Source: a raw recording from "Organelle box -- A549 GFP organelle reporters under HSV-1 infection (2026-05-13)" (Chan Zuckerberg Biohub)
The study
Live A549 human lung adenocarcinoma cells, each well carrying one GFP-tagged organelle marker, are filmed uninfected or infected with mCherry-tagged herpes simplex virus 1 at MOI 3. The collection records several organelles, cell morphology and nuclei over the same hours.

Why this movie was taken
It is one uninfected control field (well A2, 9 fields; 16 infected fields in well B2 have this marker). Top left: GFP-GOLGA2, a Golgi apparatus marker, maximum projection that may not span the whole cell depth. Top right: label-free phase reconstructed from brightfield, one plane. Bottom left: the virus's mCherry channel, one plane. Bottom right: Hoechst (DNA), one plane. Spinning-disk confocal, 0.352 µm per pixel. Eight frames, every 3 h from 0 to 21 h after virus was added to the infected wells; no virus was added here. Cells may move, divide or detach unseen between frames. Fluorescence is reduced in size, with gamma 0.7 and fixed contrast; the brightest parts can saturate. Bleaching, drift and focus are uncorrected. Fields of one well may overlap and are not independent replicates. The field was not chosen for any event.

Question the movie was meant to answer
Without infection, what do the Golgi marker, cell morphology, nuclei and mCherry channel look like over 21 h, and do they change?

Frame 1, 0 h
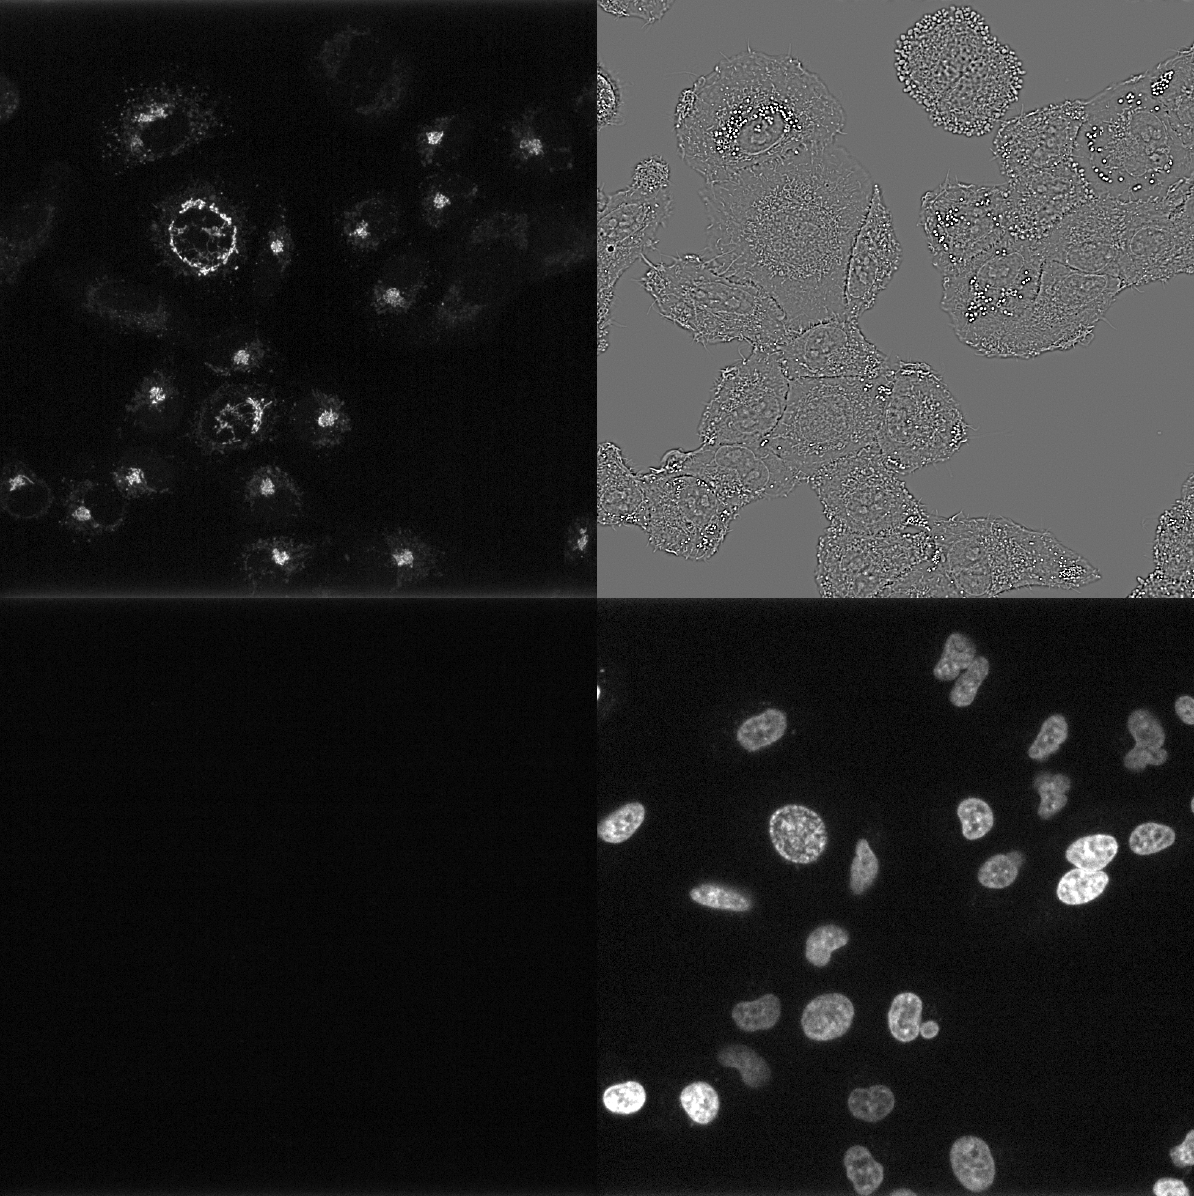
These are A549 lung adenocarcinoma cells, which grow as flat epithelial islands. Their GFP-GOLGA2 (GM130) marks the cis-Golgi matrix, which helps tether incoming ER-derived vesicles and link stacks into a ribbon. In interphase, dynein normally gathers that ribbon along microtubules near the centrosome; at mitosis it disperses, then reassembles. Herpes simplex virus is known to fragment the Golgi in epithelial cells and neurons (PMC5572415), so this uninfected field tests how much the organelle, cells and nuclei change on their own over 21 h.

At the start, most labelled cells hold a compact Golgi beside the nucleus, some with scattered puncta that may be peripheral Golgi elements or transport intermediates. Two cells with large, round nuclei (about 350 and 255 µm², against a typical 165) have opened theirs: the larger into a ring around the nuclear rim, the other into strands over the nucleus and along one side. The larger also has coarsely speckled chromatin. They may be polyploid or in G2, but one frame cannot tell. Several cells have little marker, so expression is uneven. No nucleus shows clear mitotic condensation, though lobed nuclei and a micronucleus-like body beside one suggest the chromosomal instability common in tumour lines. Refractile granules, probably lipid droplets or lamellar bodies, crowd a few cells. One rounded, granular body sits apart and holds two touching nuclei, with weak marker on opposite sides; it is probably a pair of recent daughters, or else one binucleate cell. The mCherry channel is dark, as expected without virus, and open space remains for spreading and division.

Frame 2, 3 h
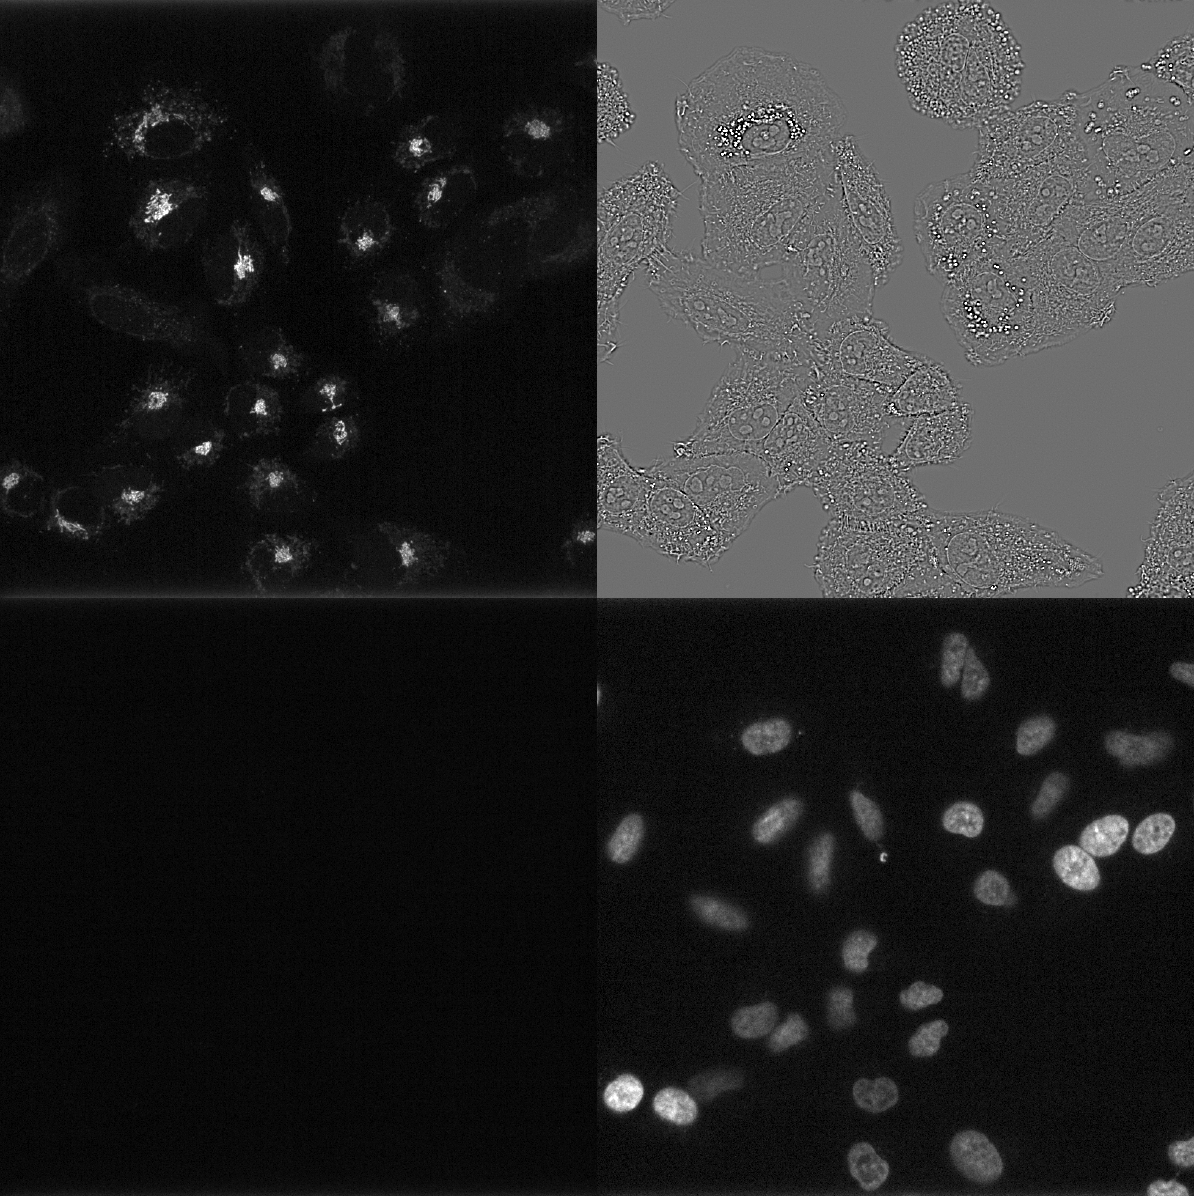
Three cells appear to have divided since 0 h, each leaving two smaller nuclei and two compact Golgi where there had been one cell. Two were the cells with large nuclei and opened Golgi: nuclei of about 350 and 255 µm² have each given way to two of roughly half that area. This supports G2 for both, and the speckled chromatin of the larger now reads as late G2 or early prophase condensation. In other mammalian cells the Golgi ribbon unlinks in G2 before breaking up at mitosis (PMC9263219). Here the daughters' Golgi is already gathered beside each nucleus, so dispersal and reassembly fit within 3 h, with mitosis itself unseen.

The third was the cell with the micronucleus-like body, whose Golgi was compact at 0 h. Its daughters lie side by side with a clear border, and the body is no longer visible; it may have joined a nucleus or left the focal plane.

Elsewhere, Golgi stay mostly juxtanuclear while cells shift and reshape. Hoechst is weaker in many undivided nuclei, so its intensity cannot measure DNA content. mCherry stays dark.

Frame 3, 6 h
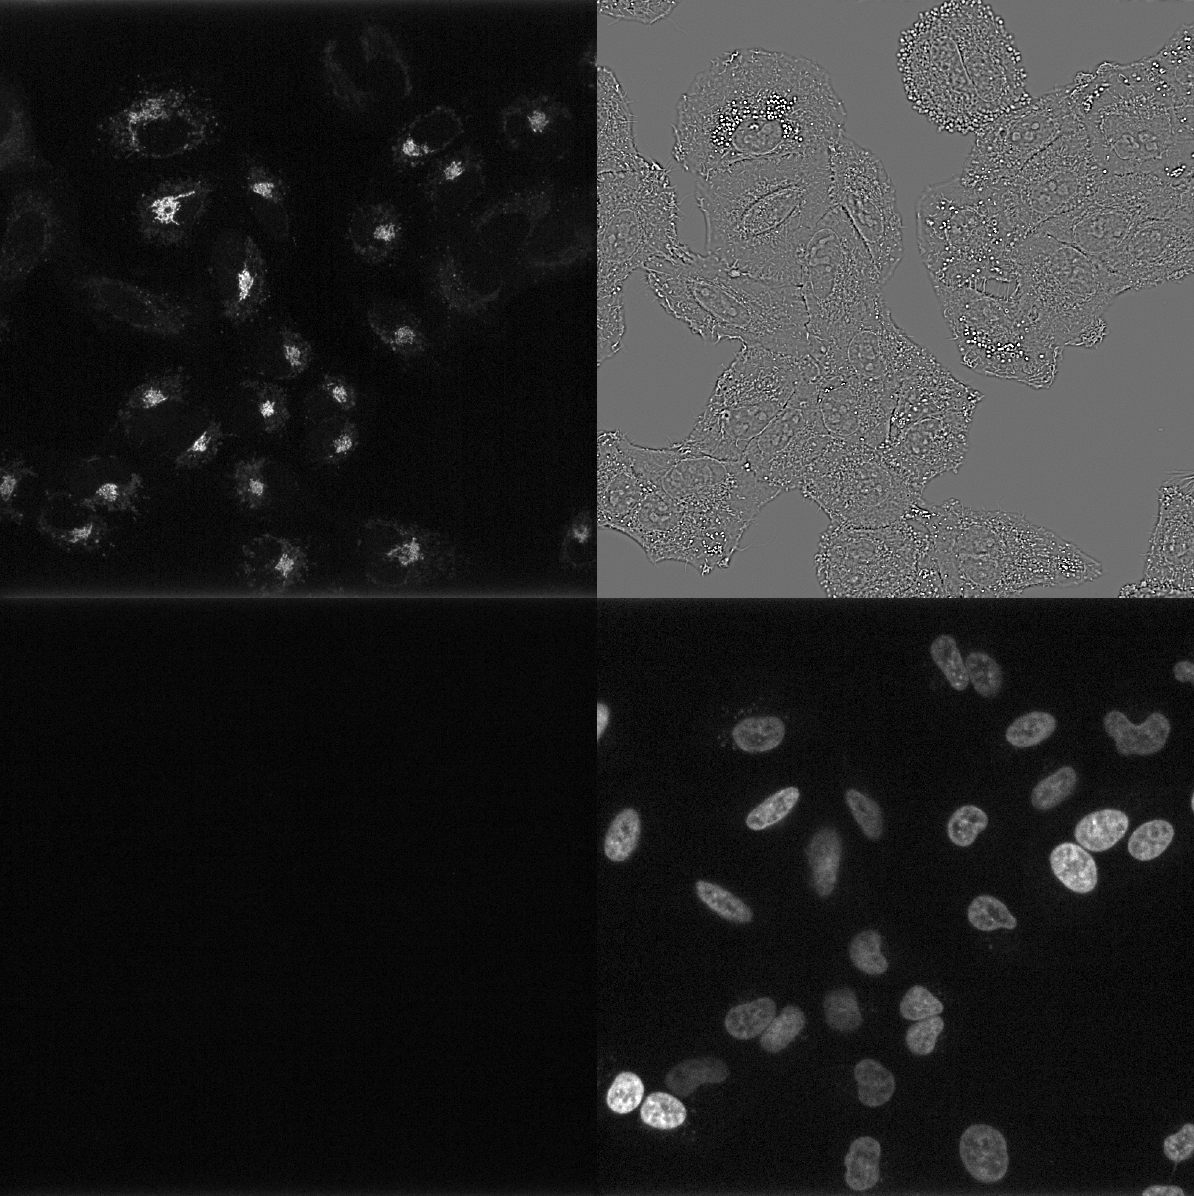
The population is between divisions over this interval: every nucleus I can follow stays single, and none shows mitotic condensation. The small daughter pair is instead re-entering the epithelial sheet. Both cells have flattened, the gap between them and the island has closed, and their nuclei now sit almost touching with smoother outlines, probably as the cells respread and rebuild adhesions. Each keeps its own compact Golgi, so reassembly has held.

Elsewhere Golgi ribbons change shape but stay juxtanuclear. One cell's ribbon has opened into radiating strands, and the Golgi over the large nucleus at the lower edge of the field has loosened. That may be ordinary remodelling or early G2 unlinking; a division there would support the latter.

In the granule-rich cell, refractile bodies keep the perinuclear cap they have held since 0 h. The faint Hoechst puncta among them, a few of which were already present, are easier to see now, perhaps dye trapped in acidic organelles. One nucleus is now plainly horseshoe-shaped. Many nuclei look sharper, but their total Hoechst signal stays well below its 0 h level, so the earlier fall was mostly bleaching or dye loss, with focus adding a little. mCherry stays dark.

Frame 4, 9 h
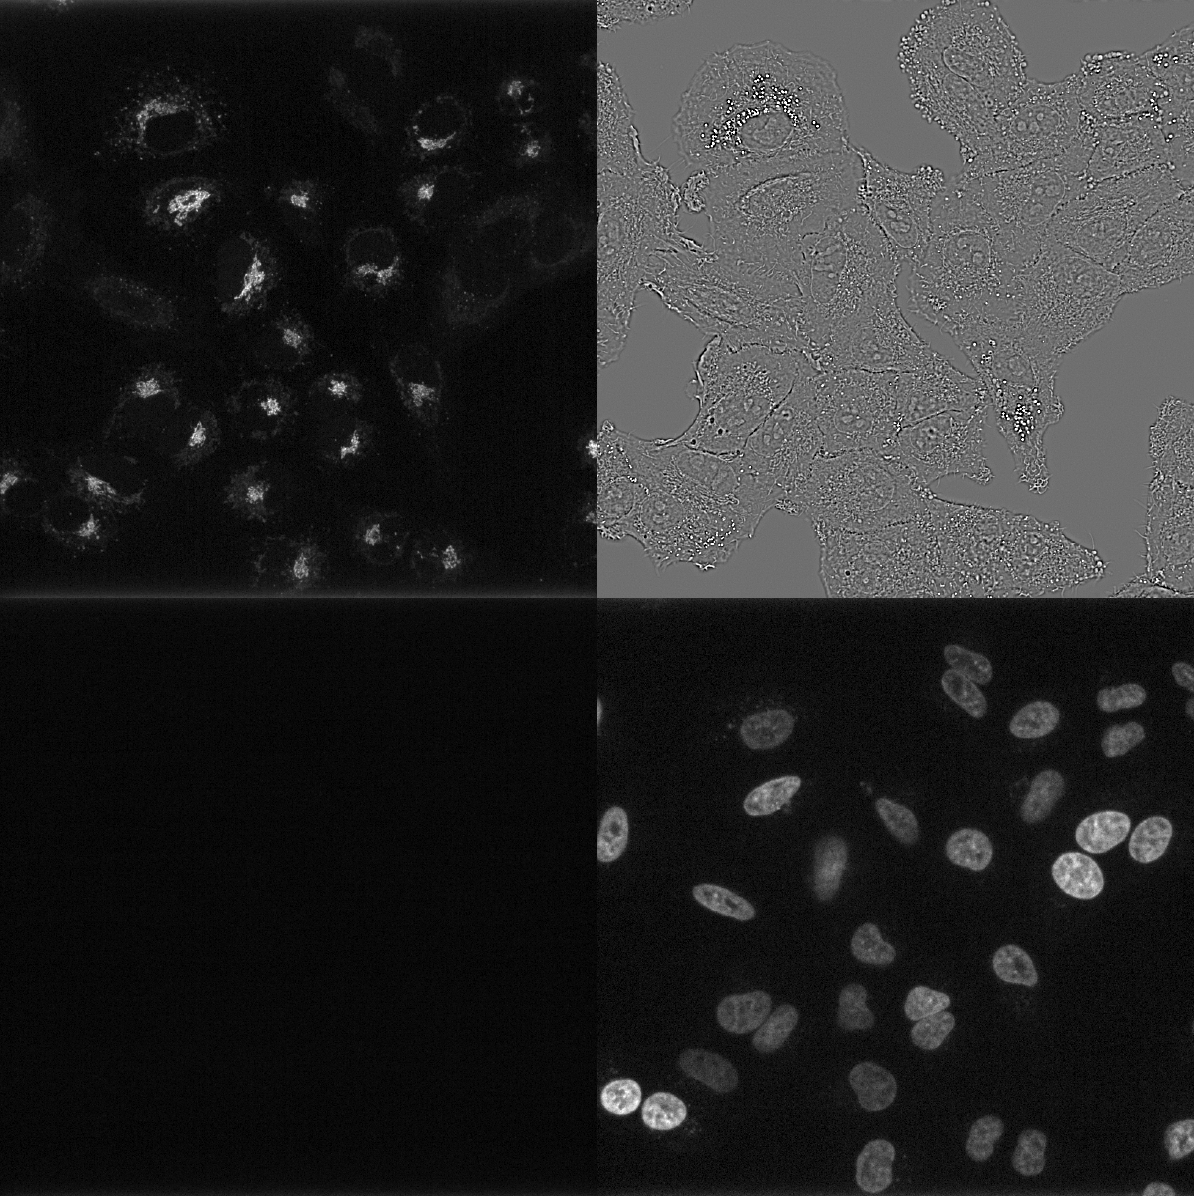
Two more cells have divided. The cell with the large nucleus at the lower edge has become two, each with a smaller nucleus and compact Golgi, so its loosened ribbon at 6 h fits G2 unlinking. The cell with the horseshoe nucleus also leaves two nuclei, two Golgi and a new border between daughters. Its Golgi was compact at 6 h, so a compact ribbon does not rule out division within 3 h. Its odd nuclear shape did not prevent division either, though chromosome segregation was unseen.

The radiating ribbon instead closed into a dense loop beside a single nucleus, favouring ordinary remodelling there. In the neighbouring island, one cell's nucleus has become about a fifth larger and rounder while its Golgi stretches along one side of the rim, possibly approaching G2.

The two islands now touch: cells on both sides have stretched into the gap, one granule-laden, probably by lamellipodial crawling that may lead to new cell–cell adhesions. The rounded, two-nucleus body is also losing its circular outline and spreading against its neighbours. mCherry stays dark, so these Golgi changes are normal cycling and migration.

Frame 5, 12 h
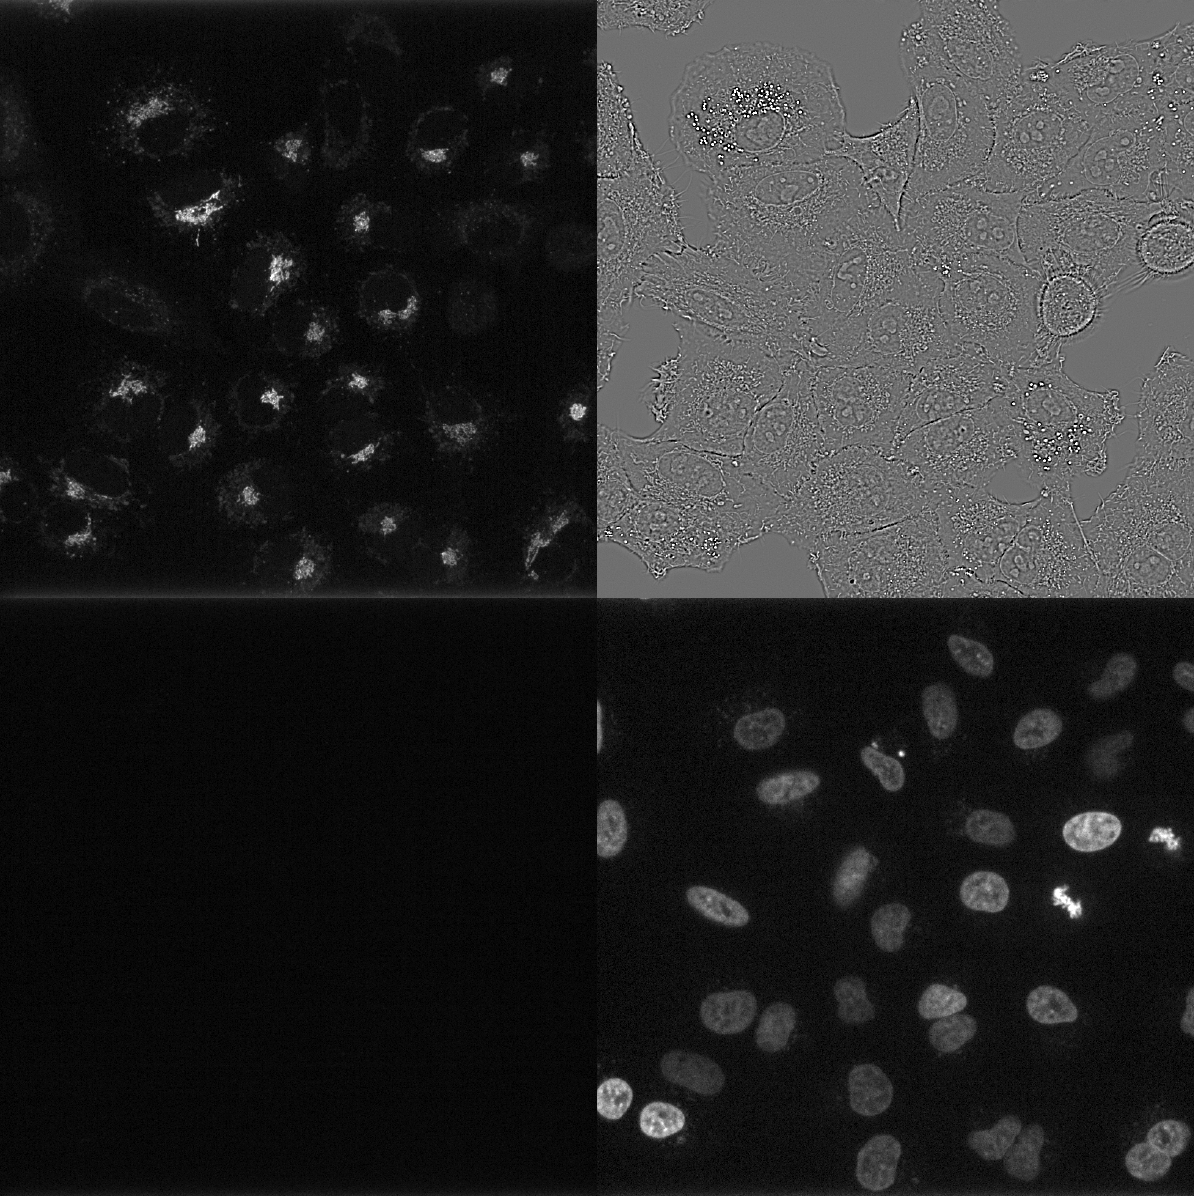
Two neighbouring cells are caught in mitosis, the first seen directly in this field. At 9 h both had intact, bright nuclei; now each has rounded up, and its chromosomes form a ragged, condensed mass, consistent with prometaphase or metaphase. Thin retraction fibres still tie them to the substrate. Neither shows a compact Golgi, only faint, diffuse GFP-GOLGA2. In other cells CDK1 phosphorylates GM130, which favours importin-α binding; importin-α then blocks the tether p115 as the Golgi vesiculates (PMC6754406). Dispersal fits here, but these cells already had little marker, so the evidence is weak. The third bright nucleus beside them stays in interphase.

The large, round nucleus flagged at 9 h is still single with Golgi along its rim, leaving G2 unresolved.

Cells have filled much of the cleft between the islands, making a more continuous sheet. The rounded, granular body from 0 h has flattened into it, and its two nuclei have moved about 23 µm apart, each with its own weak marker, as expected of two daughters spreading. The granule-laden cell has spread broadly while its Golgi loosened, probably remodelling with cell shape. mCherry stays dark, so rounding and Golgi loss of this kind need no virus.

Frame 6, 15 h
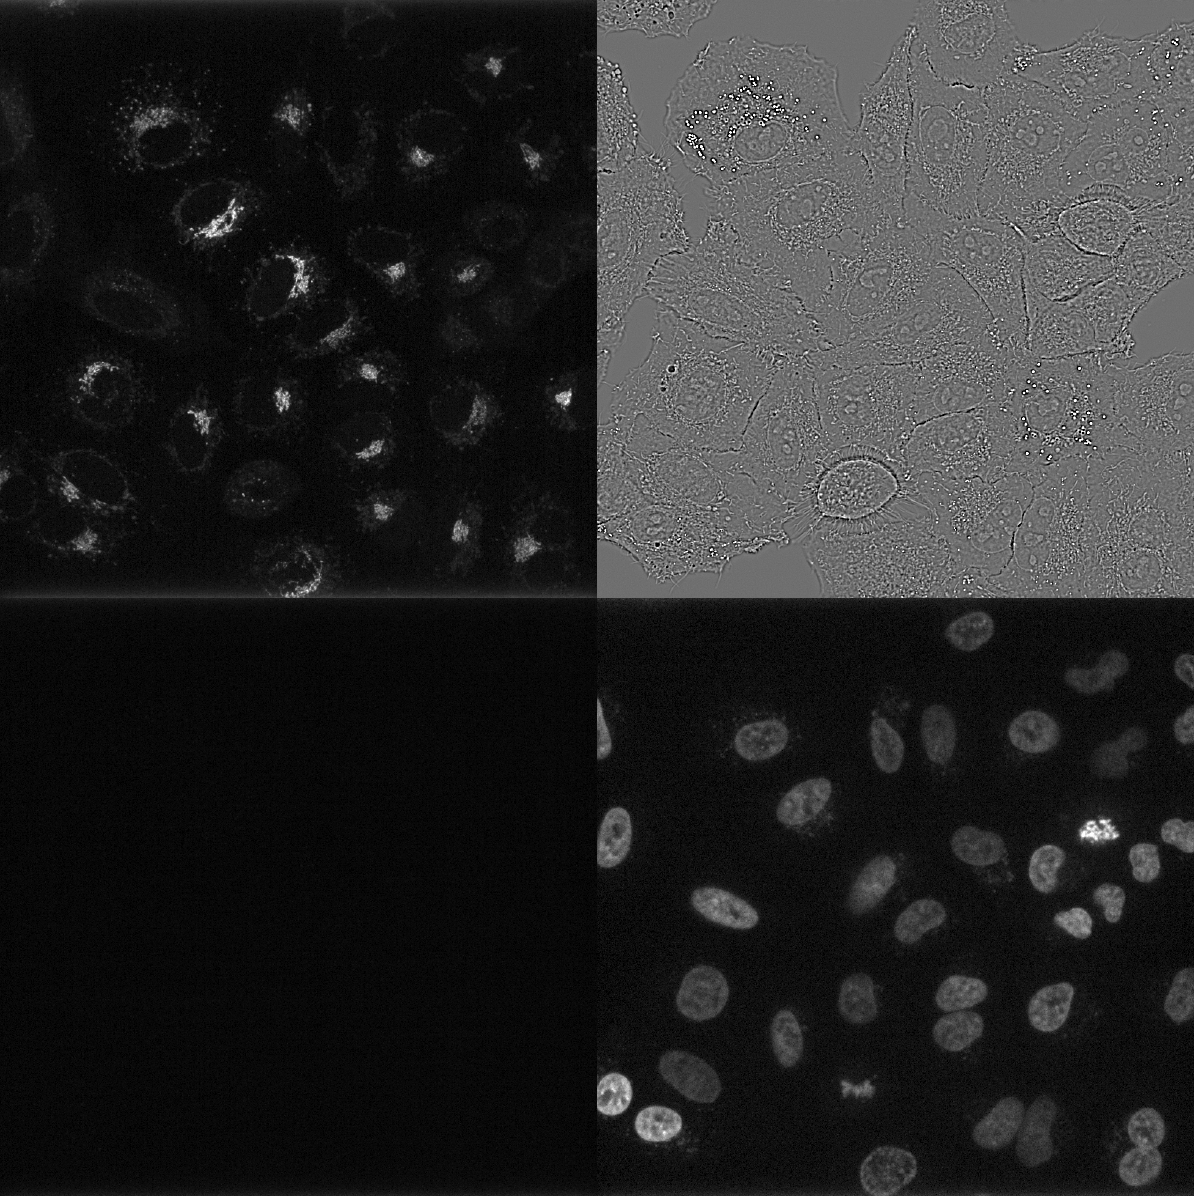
The mitotic wave moves on, and Golgi dispersal now shows clearly. In the lower island, a cell that had a bright, compact GFP-GOLGA2 ribbon at 12 h has rounded up on retraction fibres, its chromosomes a ragged, plate-like mass. Its Golgi is now diffuse signal with a few puncta, as expected when the ribbon vesiculates in mitosis. This is stronger evidence than the weakly labelled pair gave.

That pair has exited mitosis: four small interphase nuclei replace the two condensed masses, and the daughters have already flattened into the sheet. Their marker is too faint to judge Golgi reassembly. The bright interphase neighbour has itself condensed and rounded, so it was probably in late G2 at 12 h.

The large, round nucleus flagged at 9 h has no obvious daughter pair. Its likeliest match has moved toward the new daughters and is smaller, with a compact Golgi, so G2 is unsupported. At the lower edge, another ribbon has opened around a rounder nucleus, perhaps G2 or remodelling. mCherry stays dark.

